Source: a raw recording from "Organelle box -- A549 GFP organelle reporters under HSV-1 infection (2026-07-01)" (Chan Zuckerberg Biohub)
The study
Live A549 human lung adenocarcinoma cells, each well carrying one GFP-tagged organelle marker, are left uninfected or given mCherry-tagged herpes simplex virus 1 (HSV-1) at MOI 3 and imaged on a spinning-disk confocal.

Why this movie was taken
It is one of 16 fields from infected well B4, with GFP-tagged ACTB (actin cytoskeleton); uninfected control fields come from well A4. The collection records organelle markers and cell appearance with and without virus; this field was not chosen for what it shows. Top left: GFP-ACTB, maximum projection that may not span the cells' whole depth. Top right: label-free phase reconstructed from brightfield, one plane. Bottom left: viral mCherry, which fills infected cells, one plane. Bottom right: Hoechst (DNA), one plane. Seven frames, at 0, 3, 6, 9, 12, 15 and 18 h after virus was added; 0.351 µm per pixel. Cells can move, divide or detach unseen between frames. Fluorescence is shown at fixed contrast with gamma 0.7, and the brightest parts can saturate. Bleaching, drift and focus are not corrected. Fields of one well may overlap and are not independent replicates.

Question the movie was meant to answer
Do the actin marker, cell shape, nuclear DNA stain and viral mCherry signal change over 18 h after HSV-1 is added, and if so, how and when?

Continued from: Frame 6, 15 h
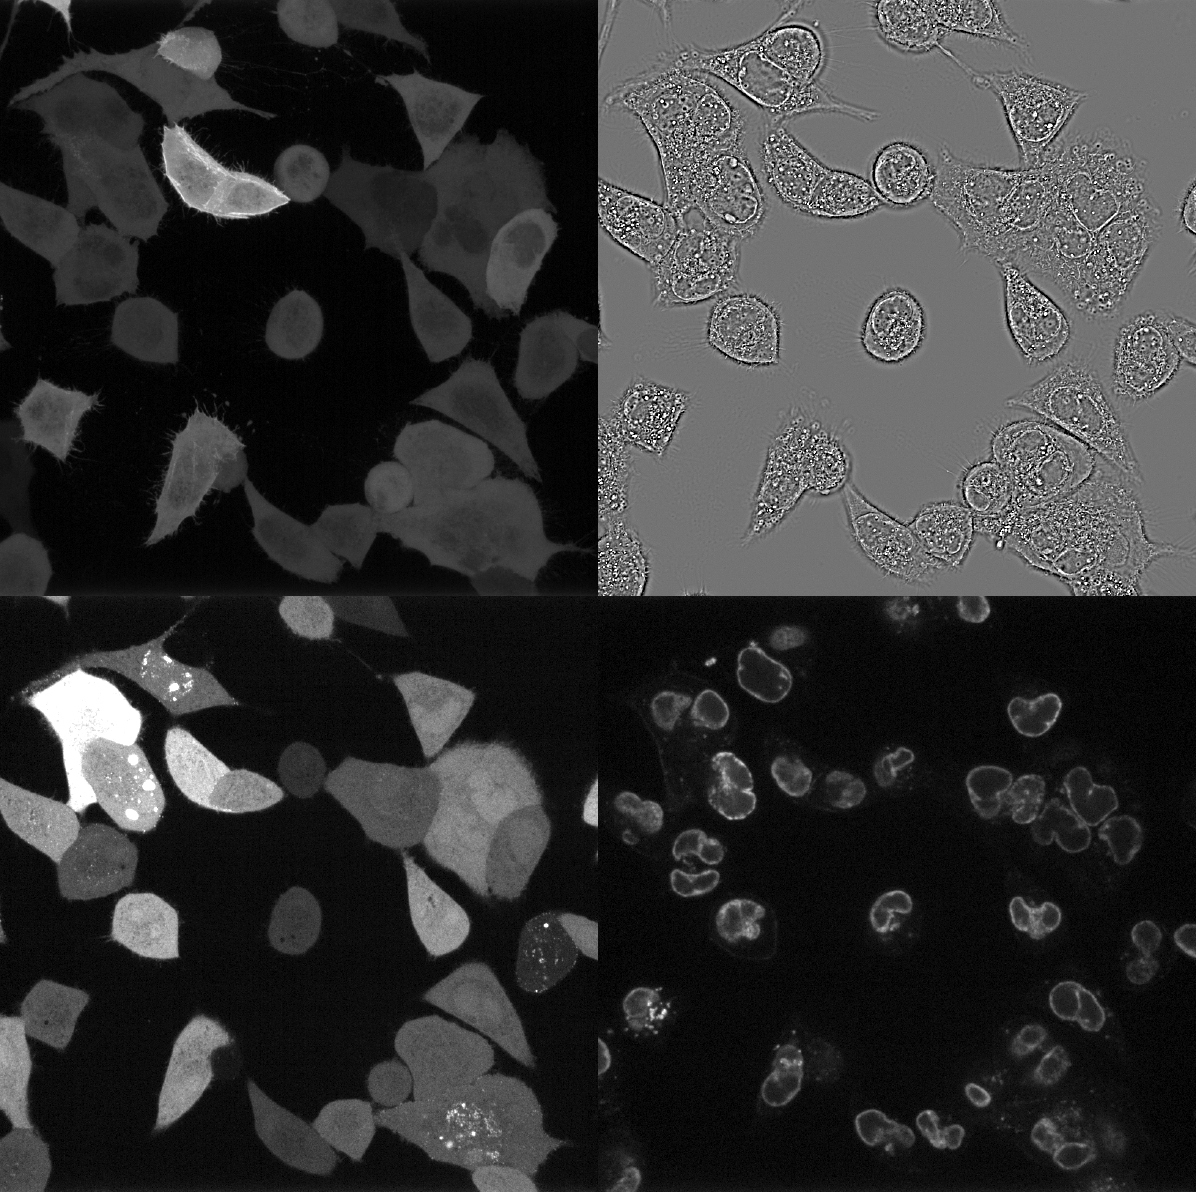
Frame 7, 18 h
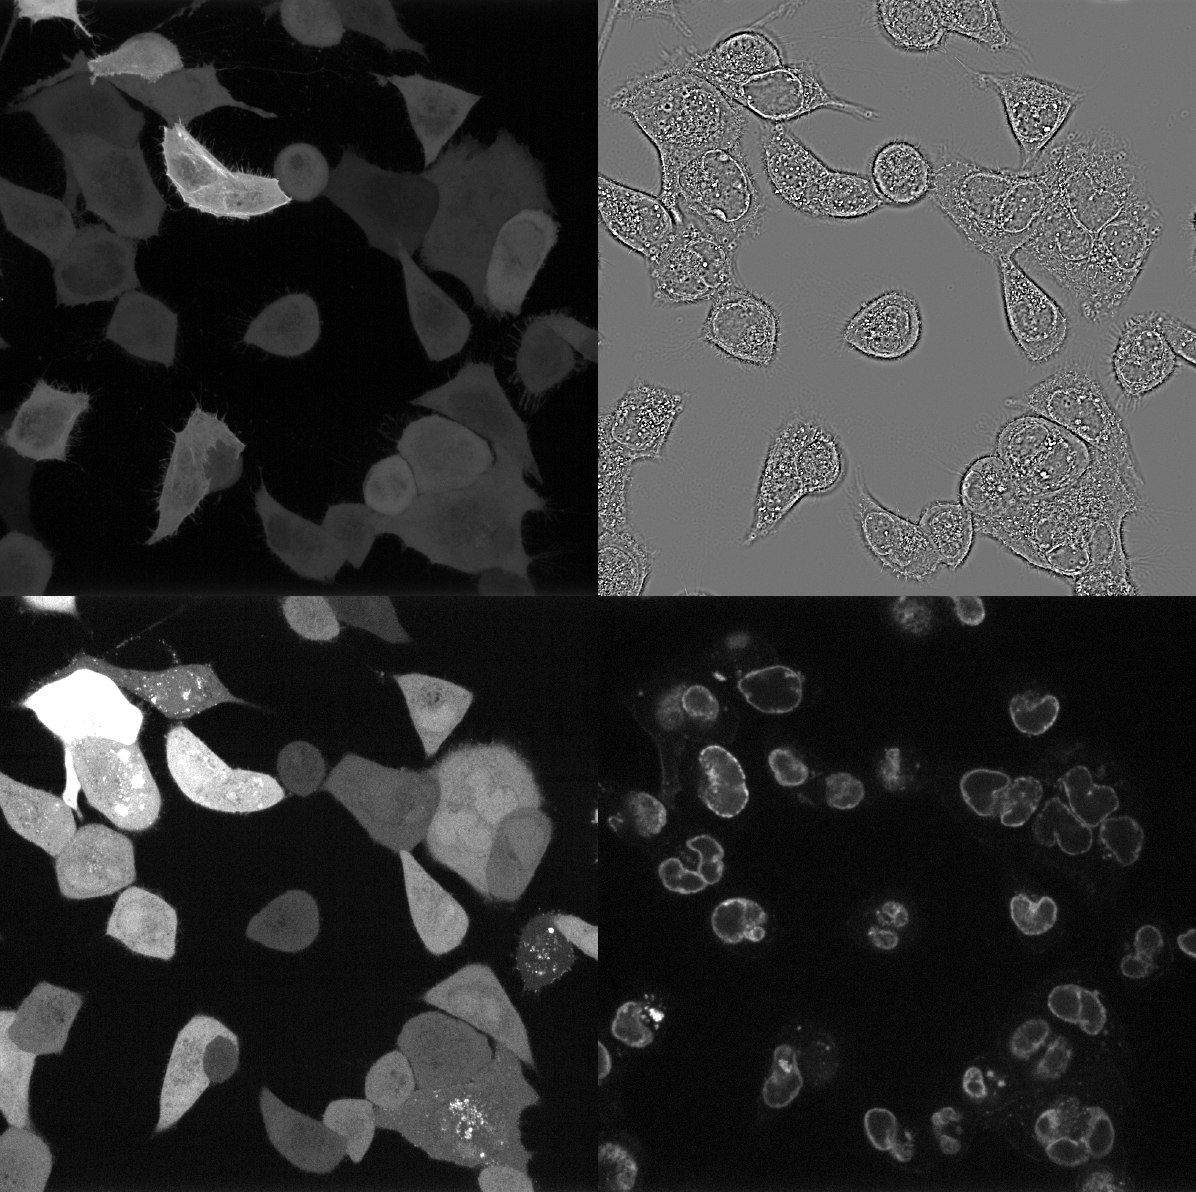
Viral expression keeps filling in the slower cells, while most late-infected cells hold their shape and remain attached. mCherry rises in the lowest cell of the left cluster, in the small cell against the GFP-ACTB-fringed cell, and in the rounded cell beside the binucleate one. The isolated cell, still weakly positive, extends from oval to teardrop. The late contraction is limited: the binucleate cell loses its side process, and the upper-edge cell's tether is largely gone.

The dimmer member of the GFP-ACTB-bright pair has reached about three quarters of its partner's mCherry. It rose stepwise from 9 h, and a GFP-ACTB line still crosses between the two, so it has probably caught up rather than fused. The bundles that ringed its nucleus earlier have not returned, whereas those along its partner's edge persist. GFP-ACTB is about a third dimmer overall than at 0 h, against little change in control wells, so bleaching alone is unlikely; lower production or dilution in fused cells could contribute.

The GFP-ACTB-bright cell by the stellate cell moves and spreads without obvious mCherry, its nucleus lacking a clear rim. Elsewhere Hoechst rims persist, consistent with replication compartments. The stellate cell's intranuclear mCherry bodies are less compact than at 15 h. Widespread lysis is not evident by 18 h.

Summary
HSV-1 turns A549 nuclei into probable sites of viral replication while cells retract and some apparently fuse. At 0 h the cells form a loose spread sheet, with textured chromatin and no mCherry. By 3 h some contract, leaving GFP-ACTB-positive fibres, and by 6 h rounding has spread and the sheet breaks up. Cell cover falls from about 66% of the field at 0 h to 43% at 6 h and 39% at 9 h, then stays at 40–42%. Individual cells re-spread from 9 to 15 h, often as they gain reporter, but the field does not recover. A few cells contract again at 15 h. Three uninfected fields instead grow almost confluent.

Faint mCherry appears at 6 h and rises sharply by 9 h, unevenly between cells. Hoechst-rich rims appear at 6 h and are widespread by 12 h, suggesting chromatin pushed outward by replication compartments. Between 6 and 9 h neighbours in the right-hand cluster probably fuse. At 18 h most cells remain attached, without evident widespread lysis.

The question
All four features change. mCherry is absent at 0 and 3 h, faint at 6 h, strong in many cells at 9 h and higher in most by 15–18 h. Hoechst changes from textured chromatin to peripheral rims from 6 h; clear rims are rare in controls. Cell shape changes from 3 h, before detectable reporter, with only partial recovery. GFP-ACTB fibres and bundles come and go without one lasting pattern, but its brightness falls by about a third, against about a tenth or less in controls. Early Hoechst dimming also exceeds that of controls. The infected and control fields come from one well each, so well differences are not excluded, and these frames do not separate viral gene products from entry or inoculum stress.

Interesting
1. Rounding precedes reporter, occurs in all three infected fields compared and in none of three controls as a sheet-wide change. Entry signalling or inoculum stress could explain it. I am confident of the shape changes, not their cause. Compare mock inoculum and UV-inactivated virus at 10-minute intervals, then inhibit ROCK.

2. mCherry puncta in the stellate cell and its neighbour include large bodies inside the nucleus, within the Hoechst rim, growing by 12–15 h. They could be aggregates of a tagged viral protein, as described for badly tagged VP26 (PMC3432071), or reporter collecting in nuclear bodies. I am confident of the nuclear location, unsure of their identity. Test with capsid and ICP8 staining.

3. In the right-hand cluster a GFP-ACTB-bright cell and a GFP-ACTB-poor neighbour become one binucleate cell with even, intermediate GFP-ACTB and even mCherry by 9 h; the next cell over probably forms the same way. Cell–cell fusion by viral glycoproteins is the likeliest reading, with fairly high confidence. The GFP-ACTB-bright pair, by contrast, keeps a border and probably stays two cells. Test with a membrane marker, photobleaching of half a fused cell and glycoprotein B blockade.

